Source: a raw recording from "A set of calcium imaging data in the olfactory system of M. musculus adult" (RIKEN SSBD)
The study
In vivo two-photon GCaMP imaging of the adult mouse olfactory system, from sensory neurons to mitral/tufted cells. The collection compares activity under different nasal airflows (natural breathing, artificial sniffs, continuous flow) and with odors at several dilutions.

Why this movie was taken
It is one trial of a benzaldehyde/valeraldehyde series under periodic or continuous airflow. Here the label indicates benzaldehyde 1:100 with continuous airflow instead of sniff pulses; the odor itself may be pulsed. Filmed are olfactory bulb mitral/tufted cells, inferred to be their dendrites in glomeruli; the GCaMP variant is not recorded. Both panels show the same 509 x 24 µm strip, 0.66 µm per pixel. Top: fluorescence, gray, lightly smoothed. Bottom: dF/F against the 47-52 s mean, 4 µm blur, detector offset not subtracted: black no change, red +30%, yellow +80%, white +150% or more, blue -25%, cyan -50%. 207 frames, 0.106 s apart, each the mean of 3 scans, cover 47.0-68.8 s of a 76 s recording. Stimulus times are not recorded; odor onset near 54 s is only inferred from sampled trials of the series. No motion or bleaching correction; the strip is narrow, so movement can mimic signal change.

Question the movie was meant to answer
Does mitral/tufted calcium change around odor presentation under continuous airflow, and if so where, when and with what time course?

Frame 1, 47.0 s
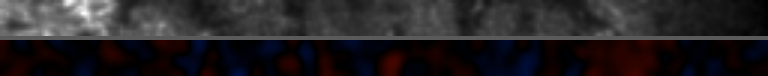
The mitral and tufted cells are at rest here, with no concerted calcium response. The strip probably crosses several glomeruli, seen as patches of GCaMP-filled neuropil roughly 50-100 µm wide with darker gaps between them. The brightest patch, at one end, has a coarse texture that fits tangled dendritic branches. Its brightness could reflect more indicator, better focus or higher resting calcium, so it does not by itself mean activity.

In the mouse bulb, each glomerulus collects axons from sensory neurons expressing one odorant receptor, and each mitral or tufted cell usually sends its apical dendrite into a single glomerulus. Glutamate from those axons depolarises the tuft, and calcium enters through voltage-gated channels and NMDA receptors, while periglomerular and granule cells inhibit the output. Neighbouring glomeruli can therefore be excited, suppressed or unaffected by the same odor.

Sniffing normally delivers both odor and airflow, which sensory neurons also detect mechanically, in pulses. Continuous flow removes that rhythm, so the trial asks what benzaldehyde evokes without it.

For now, the dF/F shows only weak, scattered rises and dips, mostly noise-sized. One glomerulus toward the dim end is modestly raised across much of its width, perhaps from spontaneous activity or slight tissue movement; a single frame cannot separate these.

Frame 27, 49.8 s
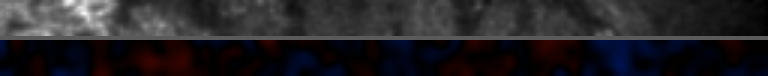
The mitral and tufted cells stay at rest over these 2.8 s. No glomerulus builds or holds a calcium rise, and the weak patches in dF/F, only a few percent when averaged over a glomerulus, change place and sign from moment to moment. That is expected before the inferred odor onset. No beat near 0.6 s stands out, although that is the artificial-sniff period of this series and a periodic-flow trial in another field shows it clearly before odor. So the tufts are not being paced by airflow here. Activity driven steadily by continuous flow would be hidden, because dF/F is referenced to 47-52 s.

The glomerulus near the dim end, modestly raised in the first frame, was not in a lasting active state. It swings above and below its mean and is now slightly low. This dip should not be read as inhibition. Small tissue movements, perhaps from pulse or breathing, could produce such reversals by shifting its oblique bright process and the neighbouring dark gap. Brief spontaneous input to the tuft is also possible, but photon noise is proportionally larger where resting fluorescence is low. A real odor response should outlast this flicker and fill a glomerulus coherently.

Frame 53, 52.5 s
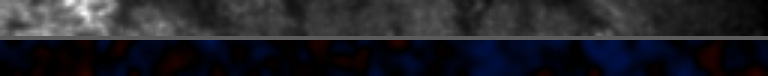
The mitral and tufted cells remain at rest, with no glomerulus building or holding a calcium rise before the inferred odor onset. The glomerulus next to the brightest patch dips by about 4% around 50.2-50.7 s and then recovers. The one near the dim end rises briefly by about 8% at 50.6-50.7 s and is low again by 52.5 s. Their timing differs, so a single bulb-wide rhythm is not evident.

Some of these weak swings span much of a glomerulus, which could reflect spontaneous receptor-neuron input shared by its sister tufts, but they are no larger than the ongoing flicker. The brightest, coarsely textured patch stays close to its mean. Sizeable sideways movement should have disturbed it most, and none is evident, so focus shifts or photon noise are likelier non-neural causes.

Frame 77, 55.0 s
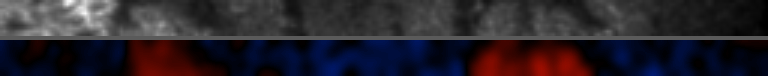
Mitral and tufted cells begin a selective excitatory response at 55.0 s; at 54.9 s every glomerulus is still at baseline. Calcium rises in the tufts of the glomerulus beside the brightest patch and in a pair of neuropil patches toward the dim end. Each gains about 8-12% averaged over its area, and up to nearly 20% within the pair, filling most of its width and largely stopping at the dark gaps, while the brightest patch keeps its texture and level. Tissue movement would hardly produce that pattern.

The timing fits the inferred odor onset near 54 s plus delivery, transduction and indicator delay. Benzaldehyde probably activates the receptors feeding these glomeruli, whose axons excite all the sister tufts together. The pair could be two glomeruli or one split by a gap: both halves start in the same frame, and together they span only about 70 µm.

The glomeruli between them sit about 4-5% low, perhaps from lateral inhibition through periglomerular and short-axon cells, but this is only just outside the earlier flicker and needs to persist. The neighbouring oblique-process region, a few percent low through much of the preceding second, does not join in.

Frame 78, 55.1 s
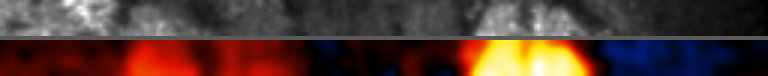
The benzaldehyde-responsive tufts go from a weak start to a strong calcium surge within about 0.1 s. In the paired patches toward the dim end, dF/F jumps from about 12% to just over 100%. The GCaMP signal visibly brightens while the dark seam stays in place, so this is activity, not movement. Both halves surge in the same frame, which favours shared receptor input but still fits two glomeruli. The seam rises a little less, probably because it holds few dendrites.

So steep a rise suggests synchronous firing of the sister cells. In rat bulb slices, external tufted cells relay receptor input to mitral cells through glutamate acting outside synapses (PMC6709216); such amplification within a glomerulus may be happening here.

The glomerulus beside the brightest patch climbs more modestly, to about 27%, and its next neighbour now joins at about 17%, perhaps from weaker or later input. The brightest patch gains about 8%. The middle glomeruli return to baseline, so the lateral inhibition suggested there is not supported; only the region of the oblique process stays slightly low.

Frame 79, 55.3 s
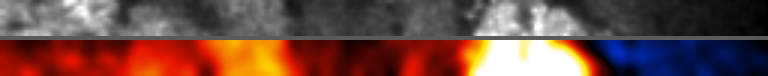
The odor response now recruits more glomeruli, in a staggered order. The tufts in the second glomerulus from the brightest patch jump from about 17% to about 58% dF/F, overtaking the neighbour that responded first and still sits near 31%. Their drive is therefore later rather than weaker. Starting early and responding strongly are separate properties here, perhaps because the receptor types differ in sensitivity as benzaldehyde builds up in the nose, or because local inhibition holds some tufts back.

The paired patches keep climbing past 150%, where the dF/F display saturates. Their seam rises too, probably partly from blurred light.

The brightest patch gains about 17%, with its texture in place, and the middle glomeruli reach about 10-18%, so excitation is spreading more widely. The oblique-process region stays about 7% low beside the strongest responders; lateral inhibition is possible, but it was already slightly low before the response.

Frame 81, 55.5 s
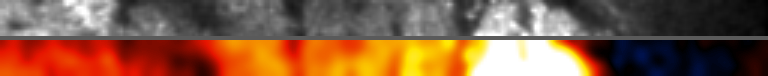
The odor response now reaches the middle glomeruli, as a third, later wave. Their mitral and tufted tufts climb from about 10-18% dF/F to about 30-37% and then 57-72% within 0.2 s. GCaMP brightens across both while the dark gap between them stays put, so they are late responders with a strong response of their own. Such steep onsets argue against simple light spread from the saturated pair and fit each glomerulus crossing its own threshold, perhaps as benzaldehyde accumulates or early inhibition is overcome.

The glomerulus beside the brightest patch, among the first to respond, falls from about 31% to 18%, while the brightest patch gains to about 32%. Its next neighbour peaks near 63% and is already turning down. Periglomerular inhibition could be curtailing these early responses, or the first puff of odor may be passing; two frames of decline cannot tell.

The oblique-process region drifts back to baseline just as its neighbours are most active, so lateral inhibition has little support there so far.

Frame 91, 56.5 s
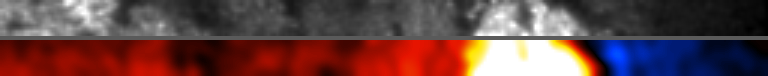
The response becomes rhythmic, and the responding glomeruli do not share one phase. The paired glomeruli stay strongly driven, peaking at about 55.4, 55.9 and 56.5 s; unclipped fluorescence puts these peaks near 200% dF/F, with a dip to about 95% at 56.2 s. The middle glomeruli do the opposite: they peak at 55.6 s, drop to about 25-37%, peak again at about 58-71% just as the pair dips, then fall to 17-28%. The glomerulus beside the brightest patch swings with the pair, between about 0 and 20%. Its next neighbour falls from about 50% to 12% with a smaller rebound.

Each group thus seems to receive repeated bouts of excitation roughly 0.6 s apart. Benzaldehyde arriving in pulses would do this, with the middle tufts driven later in each pulse or released from inhibition. Texture in the brightest patch is nearly unchanged and dark gaps stay put, so a shift of the focal plane is a poor explanation.

The oblique-process region behaves differently. It rises briefly to about 9% at 55.8 s, then falls to about -15% from 56.2 s as its process fades. Brief excitation followed by delayed inhibition fits; local loss of focus cannot be excluded from this alone.

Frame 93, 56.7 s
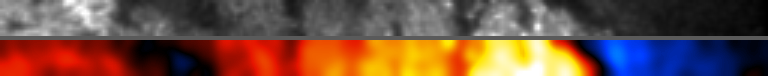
The paired and middle glomeruli swing in opposite directions again, about 0.6 s after the exchange at 56.2 s. The pair is still near its maximum at 56.6 s, then its tufts drop to about 110-115% dF/F in one frame while the middle glomeruli climb from about 28-37% to 52-67%. The glomerulus beside the brightest patch fades from about 15% to near baseline over both frames, whereas its next neighbour and the brightest patch gain to about 25%.

The interval matches the 0.6 s artificial-sniff period used elsewhere in this series. The odor may therefore be reaching the nose in pulses even though airflow is continuous, with each pulse re-exciting the tufts at a delay set by their receptors and local inhibition. Breathing is a weaker candidate, since no such beat was present before odor. The seam, gaps and coarse texture of the brightest patch keep their places, so sideways motion does not explain the exchange.

The oblique-process region deepens from about -13% to -21%, in step with the pair's loss. Sustained inhibition is likely but not proven.

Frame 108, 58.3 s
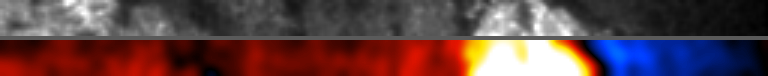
Benzaldehyde drive to the paired glomeruli persists about 3 s after their surge, but in bouts. The pair peaks at about 57.2 and 57.7 s and again by 58.3 s, with lows near 80% dF/F at 56.8, 57.5 and 58.0 s. The middle glomeruli peak at each of those lows, reaching about 55-75%, and fall to about 15-30% between them. Their excitation does not fade gradually; it is renewed every 0.6 s.

The glomerulus beside the brightest patch follows the pair, dipping to baseline or just below at its lows and returning to about 15% at its highs. The brightest patch peaks between the two groups. This orderly sequence across glomeruli looks like pulsed receptor input arriving at glomerulus-specific delays, with inhibition perhaps shaping each decline. A tilt of the focal plane could raise some regions and lower others, but it would not readily produce these intermediate phases, and the brightest patch keeps its fine texture.

The oblique-process region stays suppressed, varying between about -17% at the pair's peaks and -26% at its lows. It therefore carries a weak version of the pair's rhythm on top of a sustained loss.

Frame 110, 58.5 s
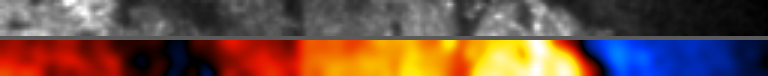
The exchange between the paired and middle glomeruli returns on schedule, a little over half a second after the last one. Middle tufts climb from about 15-22% to 27-36% and then 56-68% dF/F over two frames, while the pair drops from near its peak to about 95-113%. The glomerulus beside the brightest patch sinks to baseline, and the brightest patch rises to about 26% a frame before the middle glomeruli reach their peak.

Middle peaks near 56.2, 56.8, 57.4, 58.0 and now 58.5 s give a cycle of 0.6 s, about 1.7 per second, without missed beats. Such regularity, at the sniff-pulse period of this series, points to pulsed benzaldehyde delivery rather than an intrinsic rhythm. Mitral and tufted cells can follow odor fluctuations at 2 Hz (PMC9145232), so they could follow this. The rise in the middle tufts ends sharply at a dark gap, as glomerular excitation would.

The oblique-process region stays near -20 to -23%, slightly deeper as the pair declines.

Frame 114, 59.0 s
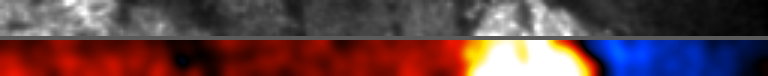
The paired glomeruli remain strongly driven about 4 s after their surge. Their tufts bottom out near 71-76% dF/F at 58.6 s and return near or above 150% at their core by 58.9 s, so the benzaldehyde response has not ended. As they recover, the middle glomeruli fall from about 53-65% to 13-21%, and the glomerulus beside the brightest patch rises from about -3% to 14%. The 58.5 s exchange has thus reversed within about 0.4 s.

The middle tufts return almost to rest between bouts, so their drive is phasic, whereas the pair never falls below about 70% and probably integrates successive bouts. Stronger input that outlasts each pulse, or slower clearing of a larger calcium load, could keep it high. No comparable swing was present before odor, which breathing movement alone does not explain; rhythmic odor-driven excitation does.

The oblique-process region eases from about -25% to -19% as the pair recovers, so it shares the rhythm weakly while staying suppressed.

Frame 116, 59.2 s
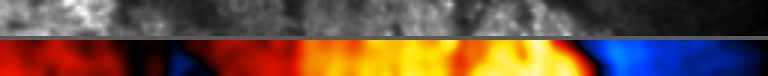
The middle glomeruli brighten again as the paired glomeruli weaken, 0.6 s after the last such exchange, so the cycle is very regular. The middle tufts climb from about 13-21% to 45-54% and then 62-78% dF/F. The pair falls from near its peak to about 90%, while the glomerulus beside the brightest patch sinks to baseline.

The rise stops sharply at the dark gap: the next glomerulus is still near 12% when the middle tufts are halfway up, reaching about 20% a frame later, and the main gaps hold their places. Phased excitation fits that selectivity. Mitral and tufted cells of different glomeruli are known to respond at different phases of the sniff cycle. Here airflow is labelled continuous, so pulses of odor concentration are the likelier pacemaker. Receptors with higher sensitivity would be driven early in each pulse, and tufts held back by inhibition would follow.

The oblique-process region dips from about -19% to -25%, its usual small deepening as the pair weakens.

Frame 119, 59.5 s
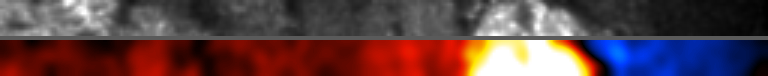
The paired glomeruli are re-excited while the middle ones lose calcium. The middle tufts start falling at 59.3 s, from about 62-78% dF/F to 50-66%, while the pair is at its low of about 75%. In the next frame the pair jumps to about 127%, and the middle reaches about 15-24% by 59.5 s. A steep rise followed by a slower fall looks like calcium transients, and fine texture and gaps hold their places.

The glomerulus beside the brightest patch recovers with the pair, from about -1% to 15%. These were also the first responders at odor onset. Over the cycles so far, the brightest patch peaks about 0.15-0.2 s after them and the middle glomeruli about 0.27 s after, so each cycle broadly repeats the order of recruitment. In another trial the same pair and middle glomeruli pulse at the same period under valeraldehyde but together, so the offset seen here depends on the odor. That fits receptor input and circuit timing, and would be hard to explain by tissue movement. Odor pulses probably pace it.

The oblique-process region eases from about -25% to -18%, weakly following the pair.

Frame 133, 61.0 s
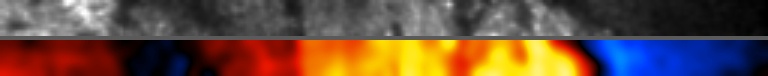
The paired and middle glomeruli keep alternating, with middle peaks near 59.8, 60.4 and 61.0 s, 0.6 s apart. The middle tufts swing between about 10-25% and 50-75% dF/F, so they have no steady plateau.

The two groups turn together: the middle rise begins as the pair passes its peak, at about 60.1 and 60.75 s, and the pair reaches its low of about 65-80% close to each middle peak. Clipping of the dF/F hides the start of the pair's fall. Near-opposite timing at every beat suggests early and late phases of one repeated odor pulse, perhaps with inhibition from the early responders delaying the late ones.

A small bright spot at the edge of the middle glomeruli returns at each middle peak. Since its neighbours rise at the same moments and the pair's inner texture is nearly the same at its highs and lows, the spot is more likely an active process than a focal shift.

Unclipped fluorescence shows the pair's peaks sinking from about 200% early in the response to about 150%, and its lows from about 95% to 65%, so benzaldehyde drive is adapting. The glomerulus beside the brightest patch dips just below baseline at the pair's lows; the oblique-process region ranges from about -18 to -26%.

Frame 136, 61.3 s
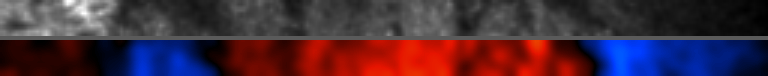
The mitral and tufted cells now lose calcium in both responding groups at once, so the alternation breaks. In earlier cycles the paired glomeruli rebounded as the middle ones declined; here the middle tufts fall smoothly from about 59-76% dF/F to 22-31%, and the pair keeps sinking from about 80% to 20%. The brightest patch also fades, to about 4%. Benzaldehyde delivery has probably stopped, about 6 s and ten beats after the first calcium rise. A longer pause between cycles is still possible.

Texture and gaps hold their places, so this looks like calcium clearing. The signal halves in roughly 0.2 s, close to the rate at which the pair fell within each earlier cycle, so the indicator is fast enough for those swings to be neural.

The glomerulus beside the brightest patch sinks to about -14%, perhaps from inhibition outlasting excitation, though loss of focus or bleaching could contribute. The oblique-process region stays near -22%.

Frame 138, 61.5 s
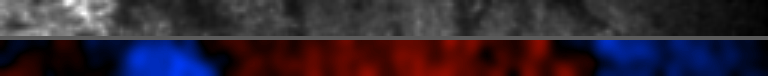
The mitral and tufted cells keep clearing calcium in both responding groups, and the fall is slowing as they approach rest. The middle tufts drop from about 22-31% to 15-20% and then 10-13% dF/F, and the paired glomeruli from about 20% to 7%. By the 0.6 s rhythm the pair's next peak was due near 61.35 s, and it has not come, which strengthens the case that benzaldehyde drive has ended. The next middle rise is only just due, so its absence would be a second test.

The glomerulus beside the brightest patch moves the other way, deepening slightly to about -17% across most of its width. Inhibition outlasting its excitation, or loss of receptor input, could explain this. Meanwhile the oblique-process region eases from about -22% to -10%, and the process becomes clearer again, as release from odor-driven inhibition would allow. These opposite changes make uniform bleaching an unlikely cause, but a local change of focus remains possible for the process.

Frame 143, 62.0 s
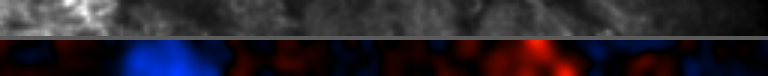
The middle mitral and tufted tufts finish clearing calcium, falling from about 10-13% dF/F to baseline by 61.9-62.0 s. Their next rise, due near 61.6 s, does not come. With the pair's missed peak, this second missed beat supports the end of pulsed benzaldehyde drive.

The paired glomeruli do not simply follow. Averaged over their area they bottom out near 6-8%, but a narrow oblique band within the pair climbs to about 30% as a thin process there sharpens, and by 62.0 s the adjoining tuft gains modestly too. This could be a weak rebound or residual drive in that dendrite; a dendrite moving into focus would look similar.

The neighbouring oblique-process region recovers over the same half second, from about -10% to baseline, with its process clearer. A repeat of this benzaldehyde trial shows the same recovery after its own last beat, which favours release from odor-driven inhibition over a chance focus shift. The glomerulus beside the brightest patch stays near -16%, so any suppression there outlasts the drive and does not share this recovery.

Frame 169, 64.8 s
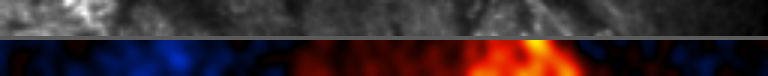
The paired glomeruli enter a second, weaker phase that is sustained rather than rhythmic. Their tufts climb over about 1.5 s from near baseline to roughly 30-37% dF/F and then creep up to about 35-45%, strongest along the oblique process at about 70%. The middle glomeruli stay near baseline until a faint gain of about 8-10% by 64.8 s. The 0.6 s alternation is absent in all of them.

Benzaldehyde pulses may therefore have ended while a weaker, steady drive remains. Odor lingering in the nose and acting on the most sensitive receptors, or an afterdischarge of the tufts themselves, could sustain the pair. The rise fills both halves, stops at their borders, and its puncta closely match those that lit up during the strong response, so the same dendrites are probably active again rather than new ones drifting into focus. A repeat of the trial shows a similar late rise in the same pair.

The glomerulus beside the brightest patch recovers slowly, from about -16% to about -6 to -10%, as fading inhibition would. The oblique-process region stays near baseline.

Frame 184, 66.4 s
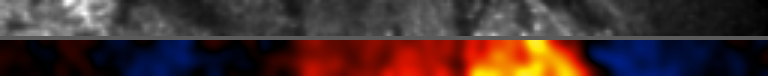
The middle mitral and tufted tufts now join the late phase clearly, loading calcium slowly instead of surging. Their dF/F creeps from about 8-10% to 9-14% by 65.5 s and 16-23% by 66.4 s, across both glomeruli and with no alternation. The paired glomeruli fluctuate between about 35 and 60%, with brief highs near 65.1 and 66.4 s, so this late activity is no longer confined to the pair.

A climb this gradual suggests a slow build-up of weak drive, perhaps lingering benzaldehyde, spontaneous firing or slow excitation after the odor, rather than synchronous bursts. Texture and gaps barely change, and the same slow climb appears in a repeat of the trial, so chance axial drift is an unlikely cause.

The glomerulus beside the brightest patch stays slightly suppressed, within a few percent of -5%. The oblique-process region drops to about -8% at 66.4 s, which is within the range of its flicker before odor, so it does not show renewed inhibition.

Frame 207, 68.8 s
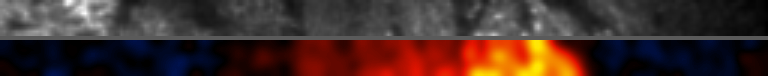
The mitral and tufted cells of the paired glomeruli stay active to the end of the movie, averaging about 40-65% dF/F more than 6 s after this late phase began, with no sign of decline. The middle glomeruli stop climbing and waver between roughly 11 and 25%, so their build-up was a small step to a weak plateau. The strong alternation seen during odor does not return. Weak tonic drive, from lingering benzaldehyde or activity within the tufts themselves, is probable. Texture and gaps are stable, and the bright puncta are those that were active during odor, which makes a lasting focus shift a poor explanation.

The oblique-process region swings between about -9% and slightly above baseline, and its process blurs when low and sharpens when it recovers. Such small, unlocked swings look more like focus than renewed inhibition. The glomerulus beside the brightest patch is now only about 2-8% low, consistent with slowly fading suppression. Neither late plateau ends here, so their duration remains unknown.

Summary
Sensory axons carrying one receptor type excite mitral and tufted tufts within a glomerulus, while local interneurons inhibit them. GCaMP reports the resulting calcium. From 47 to 54.9 s, no glomerulus held a calcium rise. At 55.0 s, the glomerulus beside the brightest patch and a pair toward the dim end began responding. The pair surged at 55.1 s and exceeded 150% dF/F by 55.3 s. The second glomerulus from the brightest patch followed at 55.3 s, and the middle ones at 55.5 s. From onset to 61 s all of them pulsed about ten times at 0.60 s, the pair and middle glomeruli nearly in opposition, with the middle peaking about 0.27 s after the pair. Pulsed odor delivery within continuous airflow probably paced this. The pair's peaks sank from about 200% to 150%. Both groups lost calcium together at 61.1-61.5 s, probably after odor offset. The pair rose again after 62 s and reached 40-65% by the end, while the middle settled near 11-25%. The oblique-process region rose briefly, then stayed about 15-26% low until the response ended.

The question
Yes, with limits. Calcium clearly changes near the inferred odor onset, in selected glomeruli: the 55.0-55.5 s frames show a fast, staggered rise that respects glomerular borders, strongest in the pair. The strong response lasts about 6 s, pulses throughout, and collapses by 61.3 s. A second trial with the same label repeats the order of recruitment, the alternation, the suppressed regions and the late plateau, all locked to its own onset about 0.3 s earlier, so chance movement is an unlikely cause. Tissue shifts sideways by less than 0.4 µm, and the brightest patch keeps most of its texture; small axial shifts cannot be fully excluded. The unsubtracted offset makes amplitudes hard to compare between bright and dim glomeruli. Without stimulus times or an odorless blank, benzaldehyde is the probable cause, not a proven one. Any steady airflow effect is hidden in the baseline.

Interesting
1. The paired and middle glomeruli alternate every 0.6 s despite continuous flow. No such beat precedes odor, and its phase follows odor onset in both benzaldehyde trials, which favours pulsed odor over breathing. Under valeraldehyde the same glomeruli pulse together, so the half-cycle offset depends on the odor. Confidence is high that this is neural, low on whether receptor timing or inhibition sets the delay. Measuring odor concentration at the nostril and imaging receptor axons in the same glomeruli would separate them.

2. The paired glomeruli become active again after the collapse, without alternation, using the dendrites lit up during odor. Lingering odor or persistent activity within the tufts could sustain them. Confidence is moderate to high that the signal is neural, low on its cause. Measuring odor clearance and imaging receptor axons alongside the tufts would test whether input persists.

3. Two regions are suppressed at different times. The oblique-process region is low during odor and recovers when it ends; the glomerulus beside the brightest patch, among the first excited, falls to about -17% only afterwards and recovers over several seconds. Both repeat in the second trial, and valeraldehyde excites the first region instead, so suppression there is odor-specific. Confidence is moderate for suppression, low for inhibition as its cause. Volume imaging with local GABA-receptor block would test it.

